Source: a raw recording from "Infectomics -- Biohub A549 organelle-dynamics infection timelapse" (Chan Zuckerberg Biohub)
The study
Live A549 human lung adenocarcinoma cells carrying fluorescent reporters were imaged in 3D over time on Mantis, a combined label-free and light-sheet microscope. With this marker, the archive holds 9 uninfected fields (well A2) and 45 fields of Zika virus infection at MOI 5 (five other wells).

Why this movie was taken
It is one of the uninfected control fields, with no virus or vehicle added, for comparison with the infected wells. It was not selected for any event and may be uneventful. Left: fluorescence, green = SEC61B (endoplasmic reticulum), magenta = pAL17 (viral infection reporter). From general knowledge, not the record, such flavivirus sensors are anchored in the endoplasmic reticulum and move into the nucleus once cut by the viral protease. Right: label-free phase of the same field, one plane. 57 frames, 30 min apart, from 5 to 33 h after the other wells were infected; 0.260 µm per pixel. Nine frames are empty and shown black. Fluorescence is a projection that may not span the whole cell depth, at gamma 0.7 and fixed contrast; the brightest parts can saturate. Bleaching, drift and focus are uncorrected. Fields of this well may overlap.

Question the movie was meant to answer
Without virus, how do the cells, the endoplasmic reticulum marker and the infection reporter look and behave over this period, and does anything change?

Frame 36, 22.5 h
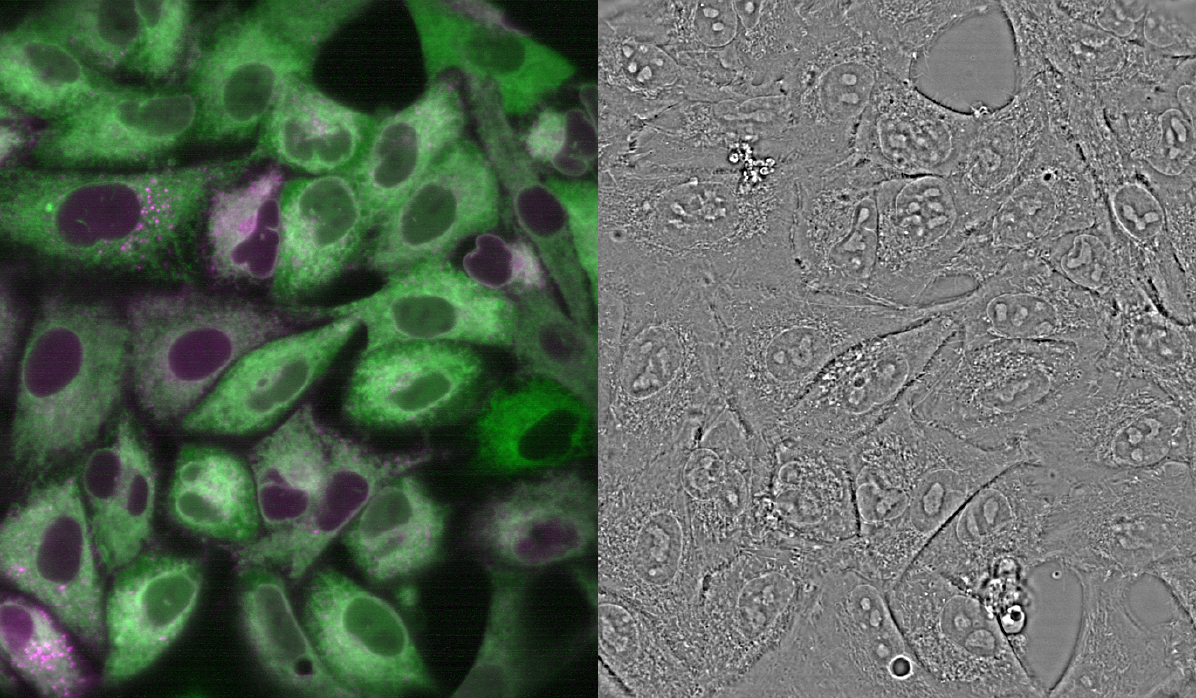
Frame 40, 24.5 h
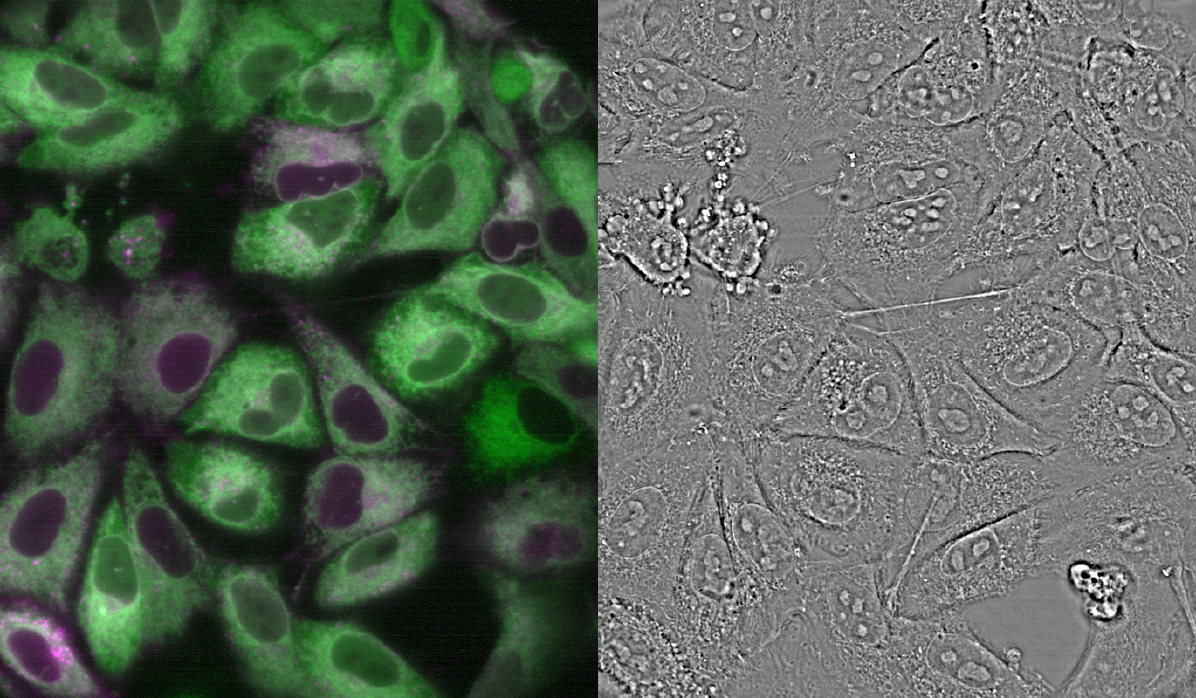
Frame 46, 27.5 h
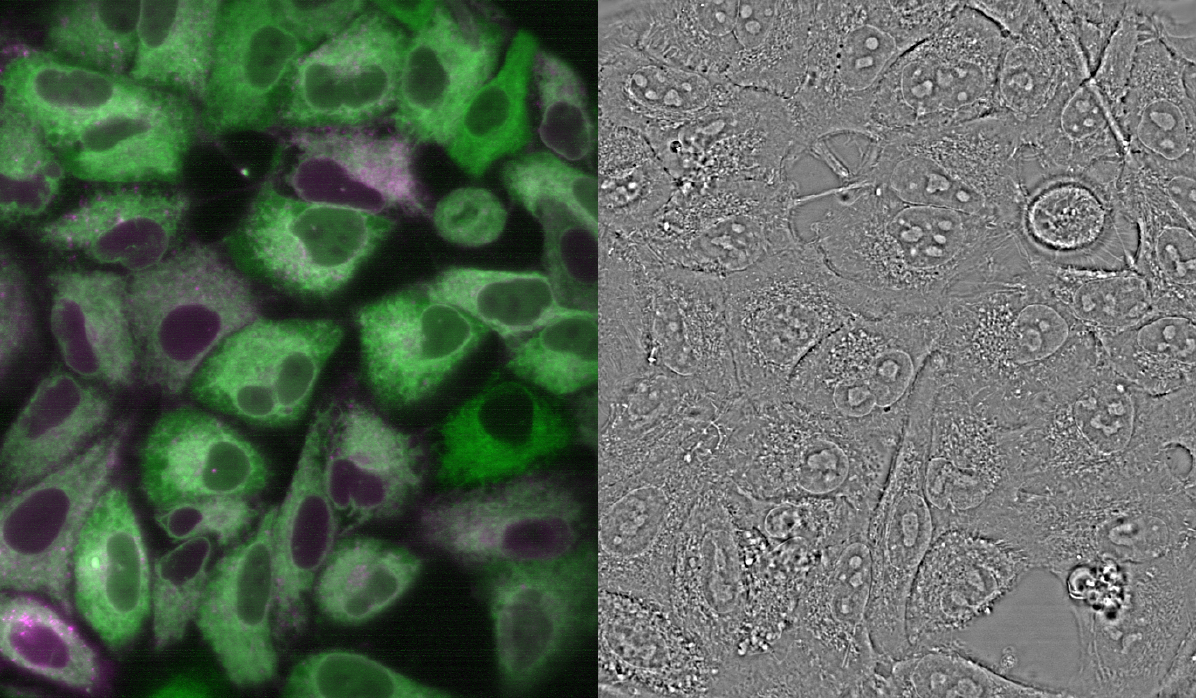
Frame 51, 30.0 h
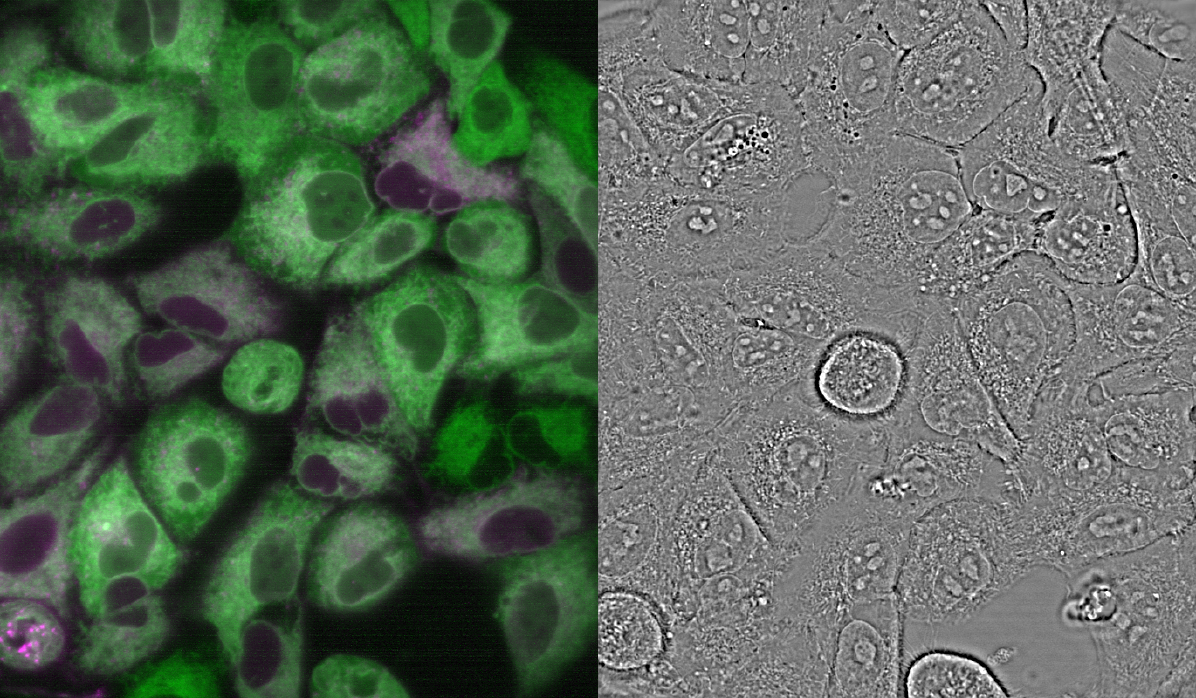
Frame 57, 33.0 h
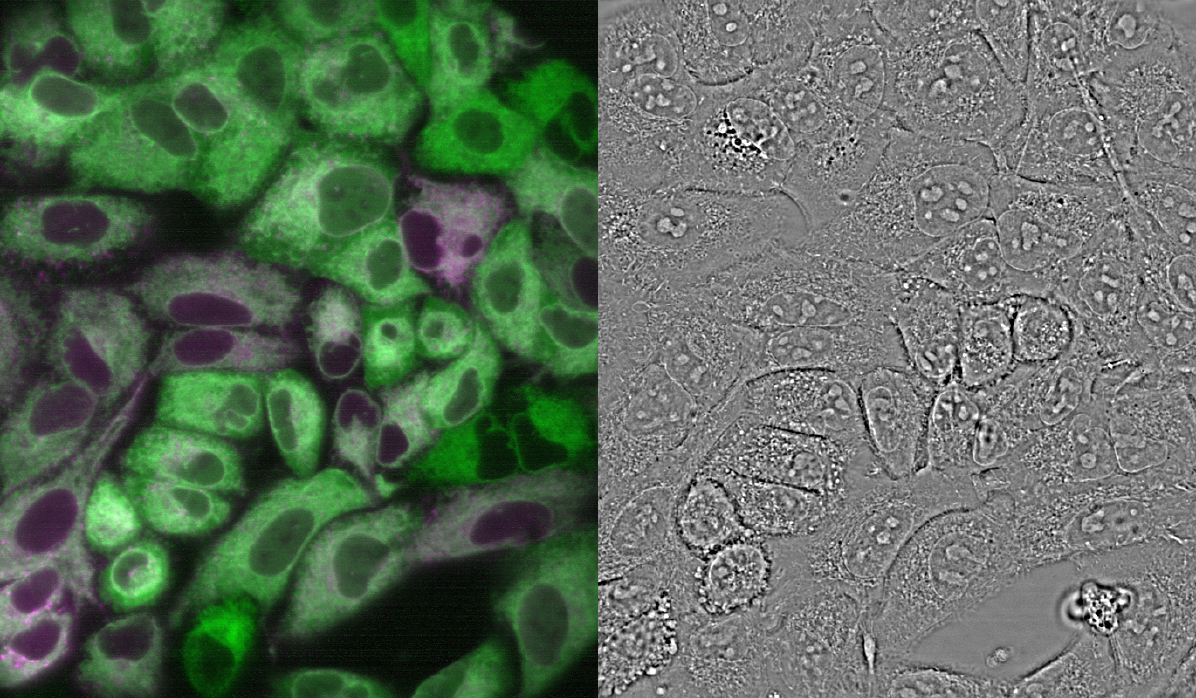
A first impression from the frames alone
Nucleolus-like spots appear as holes in the nuclear SEC61B-channel signal, hinting at a soluble nucleoplasmic pool. Several small dark spots lie inside this nucleus, clearest at 29.0-33.0 h, and phase shows several nucleoli in large nuclei of the same region. If the residual nuclear signal were only out-of-focus ER, it should not be missing specifically where nucleoli sit. Inference: some signal may come from freely diffusing fluorescent protein excluded from nucleoli, such as a clipped tag. Refraction by nucleoli could also darken these spots. This bears directly on what sets the baseline nuclear ratio.

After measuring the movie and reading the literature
Some ER-marker cells carry loose nuclear green
In roughly half of the cells measured, some of the green signal meant to mark the endoplasmic reticulum fills the nucleus and avoids the nucleoli, as a loose soluble protein would, while in the others the nucleus is nearly dark; what the loose protein is was not tested, and a quirk of the reporter cell line is the plainest guess.

Three decisive tests, photobleaching, single planes and a blot for free tag, cannot be run on these files. What follows is about where the green signal lies; that it is soluble is inferred, and what it is remains untested.

The reader saw dark spots in a large green nucleus and suspected nucleoli standing out against a soluble pool. The spots are real: over six frames they keep their arrangement and lie on the bright bodies that phase shows as nucleoli, without matching discrete holes in pAL17.

Measuring all nuclei showed two kinds of cell. Green in the nucleus relative to its surroundings is about 0.19 or about 0.48, and only 1 of 43 tracked cells lies between. Cells hardly ever change kind (2 of 389 steps), and five divisions followed by eye, not blind, kept it.

Holes belong mainly to the bright-nucleus kind: 18 of 21 tracks against 3 of 14, median 13% against 2%. This holds at equal surrounding brightness (12% against 2%). Red dips are 2-4%, and an artificial 12% dip in red was recovered, so the test could see one. In dark nuclei an artificial dip moved the group median but was rarely significant in a single nucleus, so small pools there cannot be excluded.

The pattern repeats in an overlapping uninfected field (17 of 24 against 4 of 17) and in infected wells A4 (4 of 4 against 3 of 13) and B4 (5 of 6, but also both of only two dark-nucleus tracks). It does not need infection. In infected wells nuclear pAL17 also avoids nucleoli more than in uninfected cells.

Refraction would act on both colours and both kinds of cell; it may add the small red dip. Overlying ER has no reason to spare nucleoli. Projection mixes planes and so weakens holes; it cannot by itself put them on phase nucleoli in one kind of cell and one colour, but the depth of a hole cannot be read as concentration. Averaging did not create it: it is visible in single frames.

Against a simple even pool, the extra green of bright-nucleus cells was equal in nucleus and cytoplasm only in the main movie; in the other three the cytoplasm gained more.

Nucleolar exclusion of free GFP is known (PMC2660426). What is left is its presence in part of this reporter line, most plainly a mixed population. It matters for ratios: nuclear pAL17 divided by nuclear green is 2.6 in one kind and 0.5 in the other without virus, so a FlavER-style ratio would need sorting by kind.

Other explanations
Out-of-focus or overlying ER only: fits low cells; does not explain high cells, since at equal perinuclear brightness low cells have N 0.059 and no hole, high cells 0.167 and a 12% hole. About 6%.
Refraction or absorption by nucleoli: should act on red and on low-class green. Red shows 2-4% and the injected test shows that a 12% red dip would be seen, so it may supply a minor part. About 4% as the main cause.
Gaps in overlying ER: would not follow phase nucleoli and should appear in pAL17, which shares the ER. About 2%.
Bleed-through from pAL17: high-class nuclei are not redder (0.085 against 0.104). About 1%.
SEC61B in the inner nuclear membrane: rim or sheet signal expected, not nucleolar holes. About 2%.
Within the soluble reading, not separable: clipped tag, free fluorescent protein from another insertion, fusion not inserted into membrane, mixed population of two lines.

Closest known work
Nearest: PMC2660426 (opened at passages): inert eGFP monomers to tetramers spread evenly in the nucleus but are practically excluded from nucleoli. Same physical sign; differs in being deliberately free eGFP. What is left as new is only its appearance in part of a SEC61B reporter population, in two stable classes.
PMC6053083 (opened at passages): GFP in HeLa has a concentration gradient at the nucleolus border and slower diffusion inside.
PMC9640912 FlavER (opened at passages): ER-anchored protease reporter plus luminal ER marker, scoring infection as reporter/ER ratio in the nucleus. Closest use case; the passages read do not report a soluble ER-marker pool or two cell classes.
PMC6679011 (abstract only): label-free tomography of nucleoli.
No paper found on a soluble nucleoplasmic pool in SEC61B lines; the search covers titles and abstracts only.

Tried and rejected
A first whole-field measurement returned no output and was rewritten. Pooling all nuclei gave a weak effect (31% over null+2SD) because two classes were mixed. An exactly equal excess in nucleus and cytoplasm held in the main movie but failed in the other three and is withdrawn as evidence. Automatic segmentation misses lobed and touching nuclei and includes some errors.

